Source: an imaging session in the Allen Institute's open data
# Somatostatin cells that warm up: the second look at a picture often beats the first

Most neurons in visual cortex respond best when something new appears, and a short rest refreshes them. The eight somatostatin (Sst) interneurons recorded in this mouse mostly did the opposite. Six of them responded more to the second flash of a new picture than to the first, most clearly when the mouse was only watching. A picture that had just driven a cell hard left it more responsive to the next, different picture. When one flash was skipped, the cells came back at little more than half strength.

The session also contained an unplanned experiment. After 25 minutes the mouse stopped doing its task but kept running. The Sst cells largely kept their picture preferences and, during running, roughly their average strength. Their responses depended strongly on the picture, on the last few seconds of stimulation and on running, and they also varied with where the eye was pointing.

## The circuit and the experiment

Other work has established the outline of the circuit. Sst cells in the upper layers of cortex collect excitation from nearby pyramidal cells and return inhibition, largely onto their dendrites. Their excitatory synapses facilitate, growing stronger with repeated use, so the inhibition they produce arrives late (Stachniak and colleagues, 2023, PMC10601374). They inhibit, and are inhibited by, a second class of interneuron, the VIP cells. VIP cells favour weak stimuli and Sst cells strong ones (Millman and colleagues, 2020, PMC7591255).

The mouse was a six-month-old male whose Sst cells made the calcium indicator GCaMP6f. Six cells lay in primary visual cortex (V1), four at a depth of 229 µm and two at 300 µm. Two more lay at 221 µm in the neighbouring lateral visual area, LM. All were imaged together about 11 times a second. Other labelled cells were visible but were not measured.

For an hour, a natural picture flashed for a quarter of a second every three quarters of a second. It repeated at least ten times, then changed to another from a set of eight, here called A to H. Licking after a change earned water. Occasionally a flash was omitted. This was only the mouse's third session with these pictures, so they were no longer new but far from overlearned. Five minutes of grey screen came before and after the task, and ten showings of a 30-second film ended the session.

Responses below are rises in fluorescence, as a percentage of the resting level (background included), after allowing for the fading signal from the previous flash. Ranges in brackets are 95% confidence intervals across trials. They describe these eight cells, not Sst cells in general.

## Neighbouring Sst cells prefer different pictures

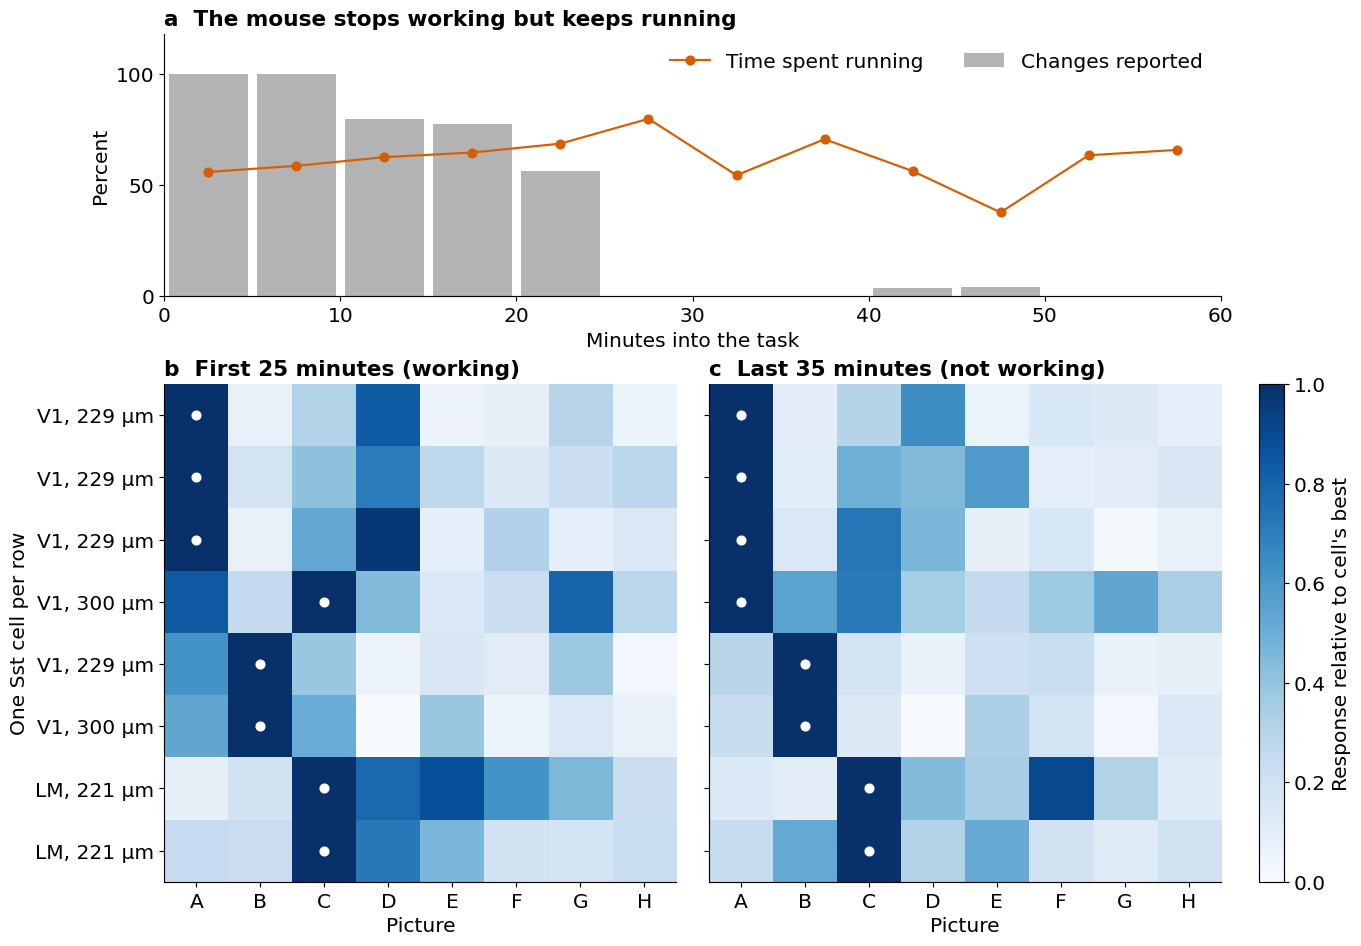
All eight cells responded to the flashes, reaching half their peak 100 to 160 ms after onset. All were also selective. A cell's best picture, marked with a dot in the figure, evoked 2.0 to 5.6 times its average response to the other seven. From these eight cells alone, the picture on a single held-out flash could be identified 47% of the time, against 12.5% by chance.

The V1 cells fell into two sets that cut across depth. Four preferred picture A over the session as a whole. The other two preferred picture B, and their preferences across the eight pictures were almost identical (correlation 0.96), although they lay well apart and at different depths. Their preferences were unrelated to those of the first set (correlations from −0.25 to 0.10). Both LM cells preferred picture C.

Cells with the same favourite also fluctuated together from flash to flash. With picture and running accounted for, the correlation averaged 0.23 within a V1 set, 0.14 between the sets and 0.09 between V1 and LM. This need not reflect separate wiring. A single fluctuating gain shared by all the cells would give the same ordering, and on the grey screen cells were no more alike within a set than between sets.

Sst activity in this patch of V1 therefore carries information about what is on the screen. Each set probably samples a partly different pool of pyramidal cells. Those pools might prefer different features, or simply look at slightly different parts of the picture. Six cells cannot establish two cell classes, and the division disappeared during the film, as described below.

## The mouse quits and the population carries on

In the first 25 minutes the mouse reported 44 of 56 changes, typically licking after about 0.48 s. It was an impatient worker, and cut short 312 of 381 trials by licking early. In the remaining 35 minutes it reported 2 of 194 changes. It was not drowsy. It ran for just over 60% of the time in both periods, its median running speed rose from 22 to 49 cm/s, and its pupil widened by about a quarter from the first ten minutes to the last.

Seven of the eight cells kept their favourite picture across this divide, and each cell's early and late preferences correlated at 0.75 to 0.97. The exception was the most broadly tuned cell, which moved from C to A. Comparing running flashes at the same stage of repetition, the population response while working was 1.00 times the later response (0.91 to 1.12). The population's response to a change did not differ detectably between reported and ignored changes.

Strength was less fixed than that average suggests. The working mouse ran and stopped in much shorter bouts. At the same time into a run, its responses were 0.83 times the later ones, whereas during stops they were about 1.4 times as large. Individual cells also gained or lost up to about a third, but their resting brightness drifted, so those changes may be optical.

These cells evidently do not need the prospect of reward to respond strongly and selectively, which suggests that their drive comes mainly from vision and movement. Because the mouse quit only once, a moderate effect of motivation cannot be separated from its changed running or the passage of time.

## The second flash beats the first

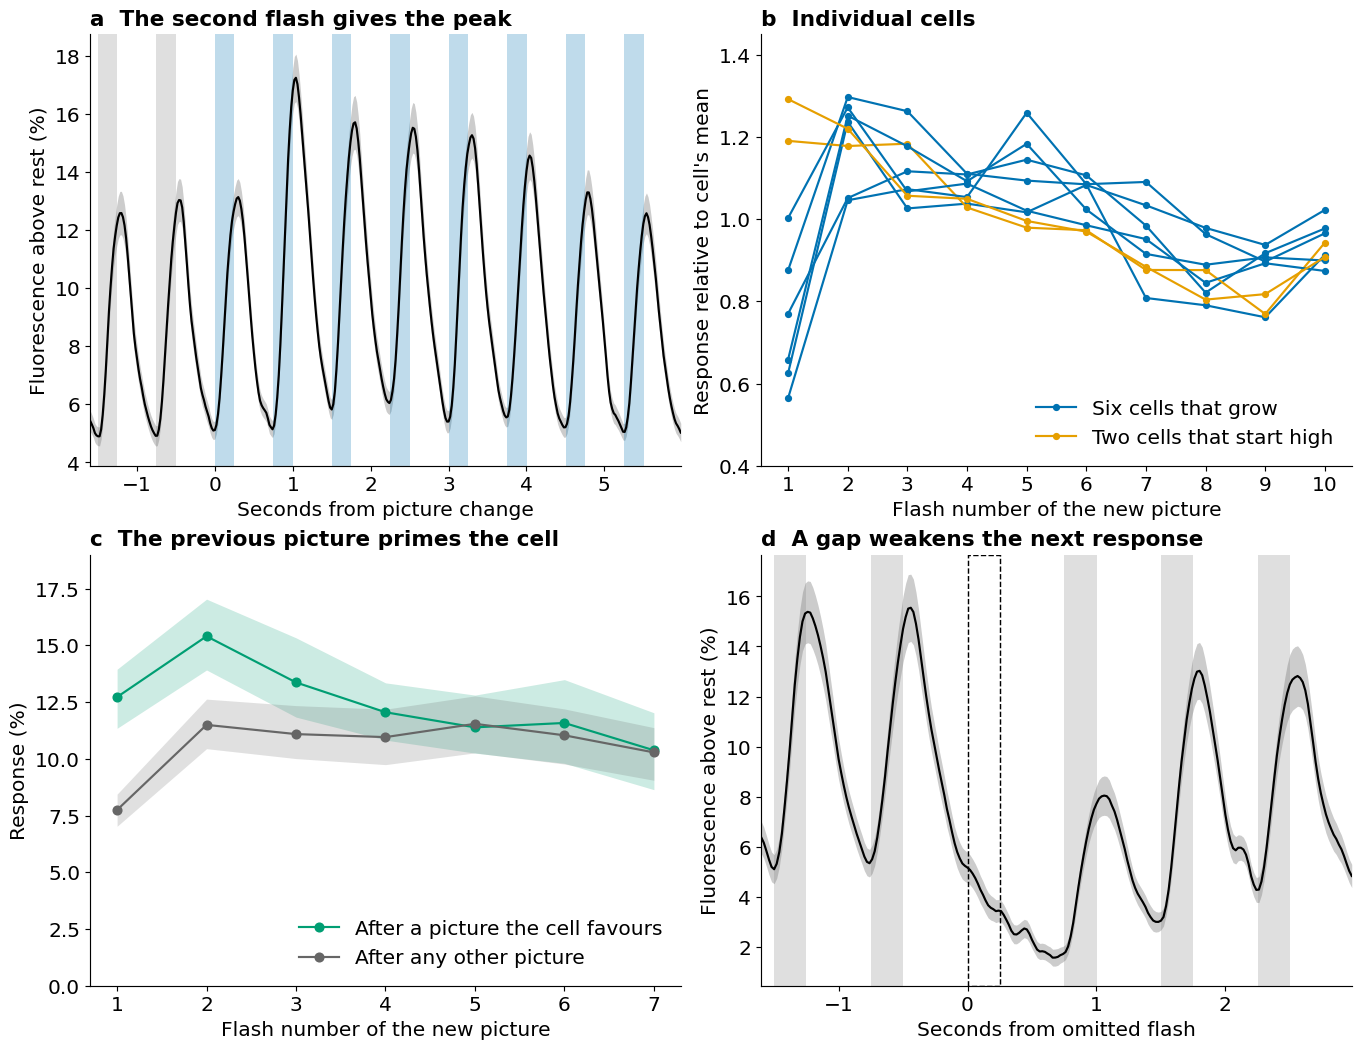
The first flash of a new picture, the event the mouse was trained to detect, hardly stood out in the average of the eight cells (panel a). It evoked 1.04 times the response to the last flash of the old picture (0.90 to 1.18). The peak came one flash later. Across 240 changes, the second flash evoked 1.37 times the response to the first (1.27 to 1.48). By the eighth to tenth flashes the response had faded by 26% from that peak, back to about its starting level.

The cells differed (panel b). Six grew significantly from the first flash to the second, by factors of 1.3 to 2.0, and the two cells that preferred picture B nearly doubled. The remaining two, one in V1 and one in LM, behaved more like conventional change detectors. They responded about 1.4 times as strongly to the new picture as to the old one, and did not grow further.

The faint glow around the cell bodies, which probably pools the axons and dendrites of many Sst cells, resembled those two. It responded 1.4 times as strongly to the new picture as to the old (1.3 to 1.6), and about equally to the first and second flashes. The late peak therefore does not spill in from the surroundings, but neither can it be assumed to describe Sst inhibition as a whole.

Reward and licking do not explain the late peak. It was clearest after the mouse had quit, with a ratio of 1.44 on 105 changes during which the mouse ran steadily and did not lick. It was also present when the mouse stood still. During the working period, however, the population ratio was only 1.08 (0.96 to 1.23). The mouse then halted to drink between the first and second flashes, which may have masked the growth, although engagement itself could also matter. The two B cells doubled even so.

A plausible mechanism combines two opposing processes. Pyramidal cells would respond most to the first flash and then adapt, while their influence on Sst cells builds with use. The product of a falling input and a rising sensitivity would peak early, but not at once. Both weakening and strengthening forms of adaptation are known among V1 interneurons (Heintz and colleagues, 2022, PMC8873261). Any extra inhibition would arrive about a second after the change, well after a working mouse has licked. It could damp the continuing response to a picture, but would come too late to shape that decision.

## A favourite picture primes the cell for the next one

If the cells simply tired, a picture that drove them hard should weaken their response to whatever followed. All eight showed the reverse (panel c). When the outgoing picture was one of a cell's three favourites, the first response to a given new picture averaged 12.7%. After any other picture it averaged 7.7%. The ratio was 1.64 (1.45 to 1.86), beyond all 500 shuffles of picture order, and it ranged from 1.3 to 2.3 across cells. The advantage was 1.34 on the second flash and had gone by the fifth, three seconds after the change.

This priming acted like a gain. It added about 9 percentage points when the new picture was itself effective, and only about 1.4 when it was poor. Simple leftover fluorescence would have added the same amount to both. Priming was also largely private to the cell: its own liking for the previous picture had about five times the influence of the liking shown by cells with other favourites.

These observations point to a memory of a few seconds held in the cell or in the inputs that converge on it, and they argue against a general wave of arousal. Facilitation at synapses shared by the two pictures is one candidate, although it is usually measured over much shorter intervals. A lingering rise in the cell's excitability is another.

The indicator is a third candidate, because it brightens disproportionately when new calcium adds to old. Assuming a steeply nonlinear indicator reduced the priming ratio to between 1.3 and 1.5, and the second-flash ratio to between 1.2 and 1.3. The harshest assumption about leftover fluorescence reduced priming to 1.2, with two cells reversing, but left the second-flash effect untouched. The direction of the population effects held throughout. Their size in spikes is uncertain, especially for priming.

## One missing flash nearly halves the next response

No cell showed a rise in average activity when a flash was omitted. Fluorescence simply continued to fall (panel d). When the same picture returned, after 1.25 s of grey instead of the usual 0.5 s, it evoked only 58% of its previous response (51 to 66%, over 114 omissions). The same comparison without a gap gave 96%. Every cell was weakened, to between 45% and 74%, and the population was back to 90% one flash later.

The loss was just as large when the mouse ran steadily through the gap, so a startled halt does not explain it. Less favourable assumptions about the indicator left the returning response at no more than about three quarters of normal.

The simplest reading is that the warmed-up state decays during the gap. There is also a circuit explanation. In this task, VIP cells ramp up their activity during omissions of familiar pictures (Garrett and colleagues, 2020, PMC7043888), and would be well placed to suppress Sst cells just as the picture returns. VIP cells were not recorded here, and that study found that they behave differently with novel pictures, so their role at this intermediate stage of learning is a guess. Either way, pyramidal dendrites probably receive less Sst inhibition for one flash after the rhythm breaks.

## Running amplifies responses, and the eye complicates the result

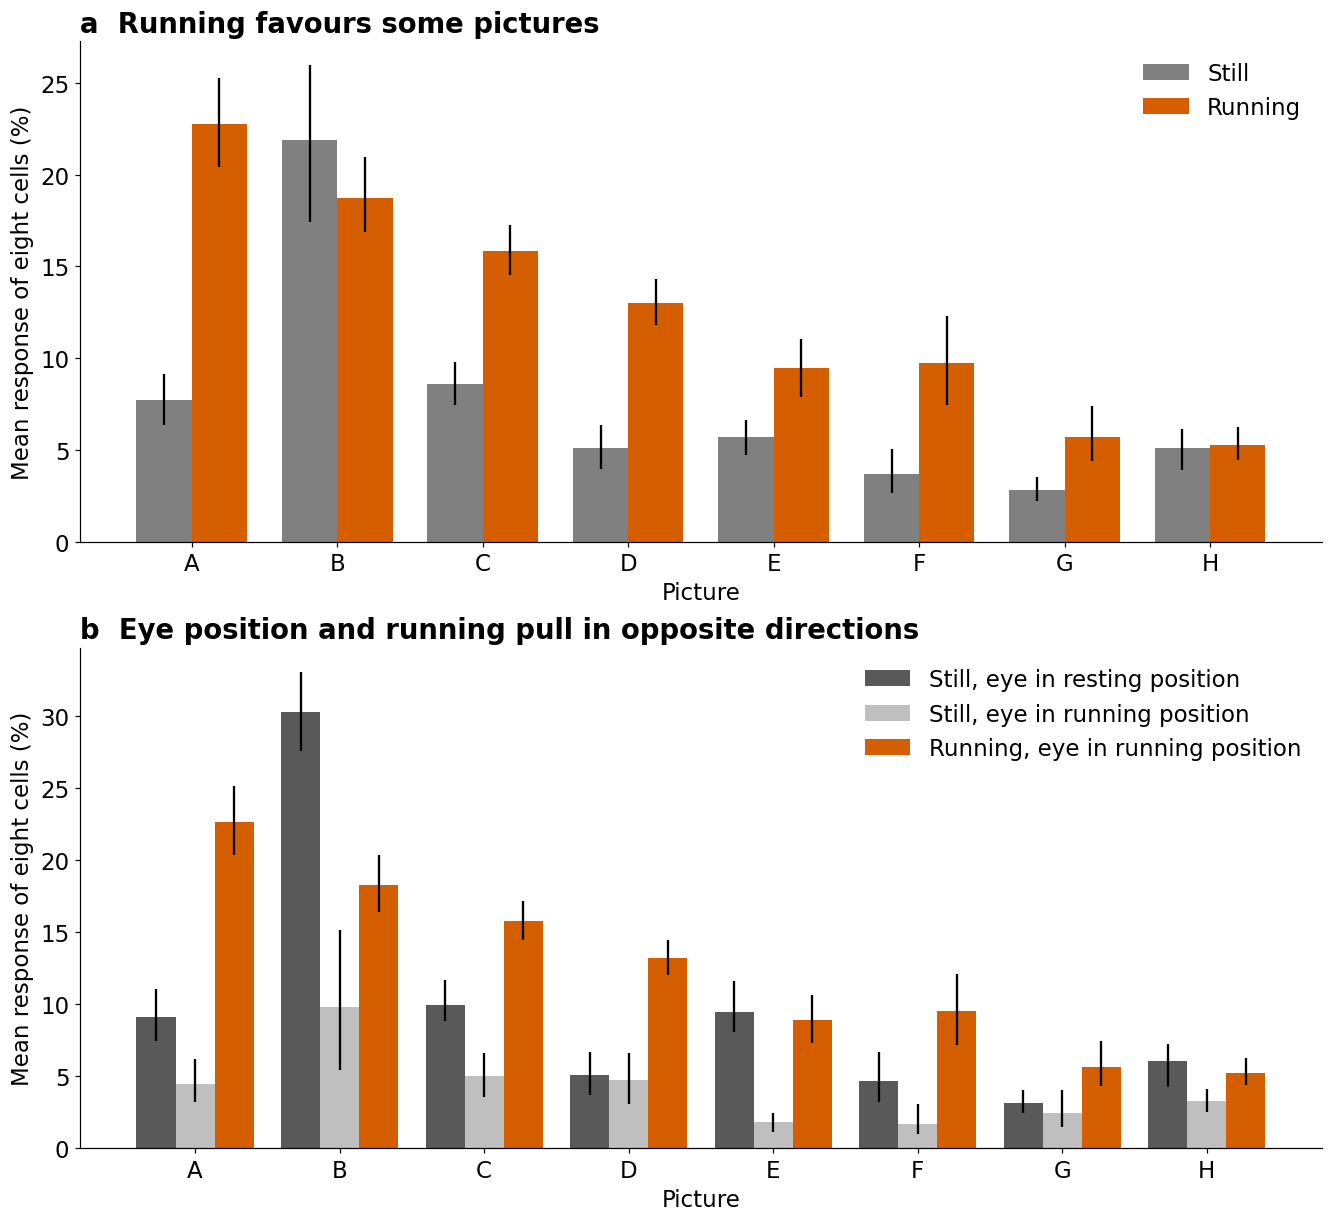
After quitting, the mouse alternated between fast runs and complete stops, mostly without licking. Running raised the population's response by a factor of 1.74 (1.56 to 1.97). All eight cells gained, by factors of 1.2 to 2.9. The change was quick: across 56 starts, responses more than doubled within two flashes. The gain then faded, to about 1.4 in runs lasting beyond 16 s. The picture could be identified from the cells on 56% of running flashes and 30% of still ones.

In most cells, running needed a pattern on the screen to amplify. On the grey screen after the task, it changed the fluorescence of seven cells by less than 2%, which also argues against a movement artefact. One deep V1 cell was the exception, brightening by 13% during runs, although it had not done so before the task. Earlier studies also found that the effect of running on Sst cells depends on visual input, but there a grey screen was enough and only darkness removed the increase (Pakan and colleagues, 2016, PMC5030095; Dipoppa and colleagues, 2018, PMC5946730). Running probably strengthens the pyramidal drive to Sst cells by more than it strengthens their inhibition by VIP cells.

Pupil size added little. Considered together, running contributed 5.6 percentage points to the response, and a pupil wider by one standard deviation contributed less than one.

The surprise was how unequal the gain was across pictures (panel a). The response to picture A tripled, from 8% to 23%. The response to picture B did not rise at all, at 22% when still and 19% when running, and neither did the weak response to H. The same cells showed both behaviours. One B cell responded to B with 74% when still and 75% when running, while its response to A rose from 6% to 22%.

Eye position accounts for part of this (panel b). When the mouse ran, its eye shifted horizontally by about a tenth of the pupil's width, and it usually moved back within a few seconds of stopping. In the still mouse, picture B evoked 30% with the eye in its resting position, but only 10% with the eye in its running position (27 and 20 flashes). The effect was not special to B. The average response to the other seven pictures halved, from 6.8% to 3.3%. With the eye in its running position throughout, running raised the response to every picture, threefold overall (2.5 to 3.6) and nearly twofold for B.

Running thus appears to do two opposing things: it raises the circuit's gain, and it brings the eye to a position in which responses are weaker. For pictures B and H these roughly cancel. The eye movement shifts the picture across the retina, but a shift might be expected to help some pictures, and none was helped. Eye position may therefore also mark an internal state. Receptive fields were not mapped, so the cause remains open.

## A film recruits the cells together, and paces the mouse

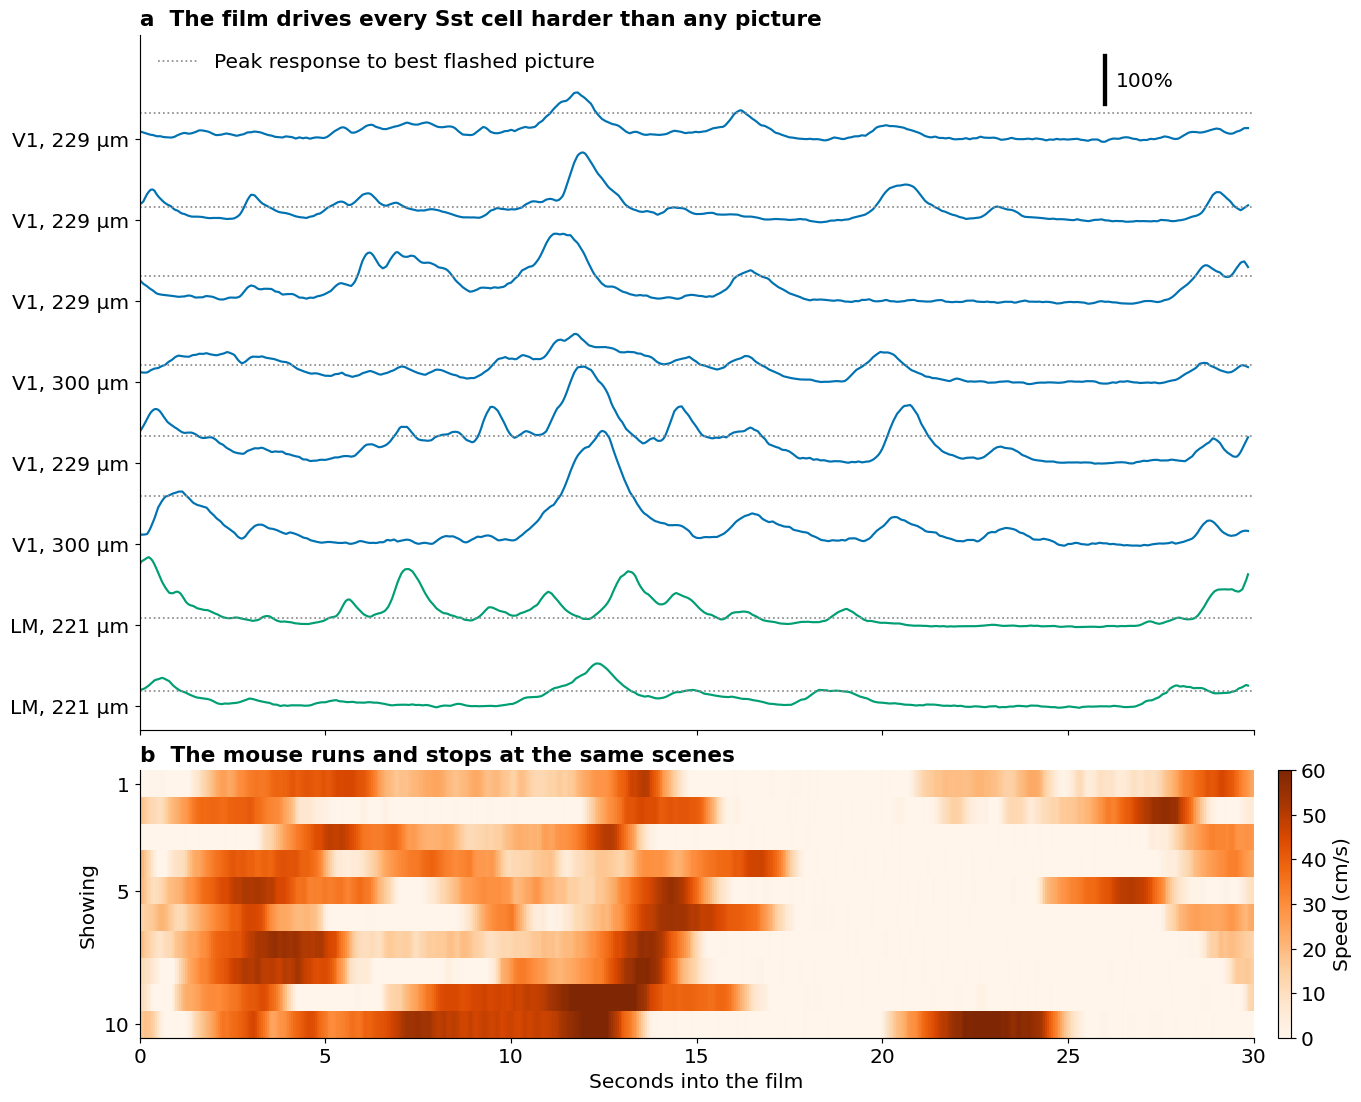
The flashed pictures used only part of these cells' range. Each cell's peak during the film was 1.8 to 9.7 times its peak for its best picture during running, with a median of 2.8. One LM cell that reached only 14% for its best picture reached about 140% in the film. Judged on the task alone, it would have seemed almost unresponsive. The film responses were reliable, correlating at 0.67 to 0.82 between single showings, whereas chance stayed below 0.16.

The division between the V1 sets vanished. Film responses were as similar between the sets (0.63) as within them (0.65). Seven of the eight cells reached their maximum in the same passage, 11.2 to 12.5 s into the film, and all eight were silent at around 25 to 27 s.

Unexpectedly, the mouse's running also locked to the film, although the film offered no task. Its speed correlated at 0.33 between showings, higher than in any of 2,000 time-shifted comparisons. It ran at around 13 s and stood still from about 18 to 20 s in all ten showings.

Some of the cells' apparent scene preference could therefore be running gain, but not all of it. Five V1 cells responded clearly at 20 to 21 s in the eight showings when the mouse was motionless. A sprint at 56 cm/s during a quiet passage produced a population signal of only 2%.

Much of the film's advantage may come from duration, because calcium accumulates during any sustained firing. The film peaks lasted roughly one to three seconds, and over an equal 0.3 s the median cell brightened only about 1.4 times as much as for its best picture. Continuous input should also favour a cell that warms up, since no grey gaps interrupt the build-up. That explanation is a guess, and the film also differed from the pictures in content and motion.

## What this session suggests

In this mouse, Sst activity reflected which picture was present and how strongly each cell had been driven during the last few seconds, scaled up by running. It was weak after a gap and reached its highest levels during a continuous film. In six of the eight cells it was modest at the moment of change, grew when the picture repeated, and then slowly faded. If the calcium signal tracks inhibitory output, those cells leave pyramidal dendrites relatively free when input first arrives and restrain them over the next few seconds, while other Sst cells respond to the change itself. That consequence remains an inference from eight active cells in one animal, with none of their targets recorded.

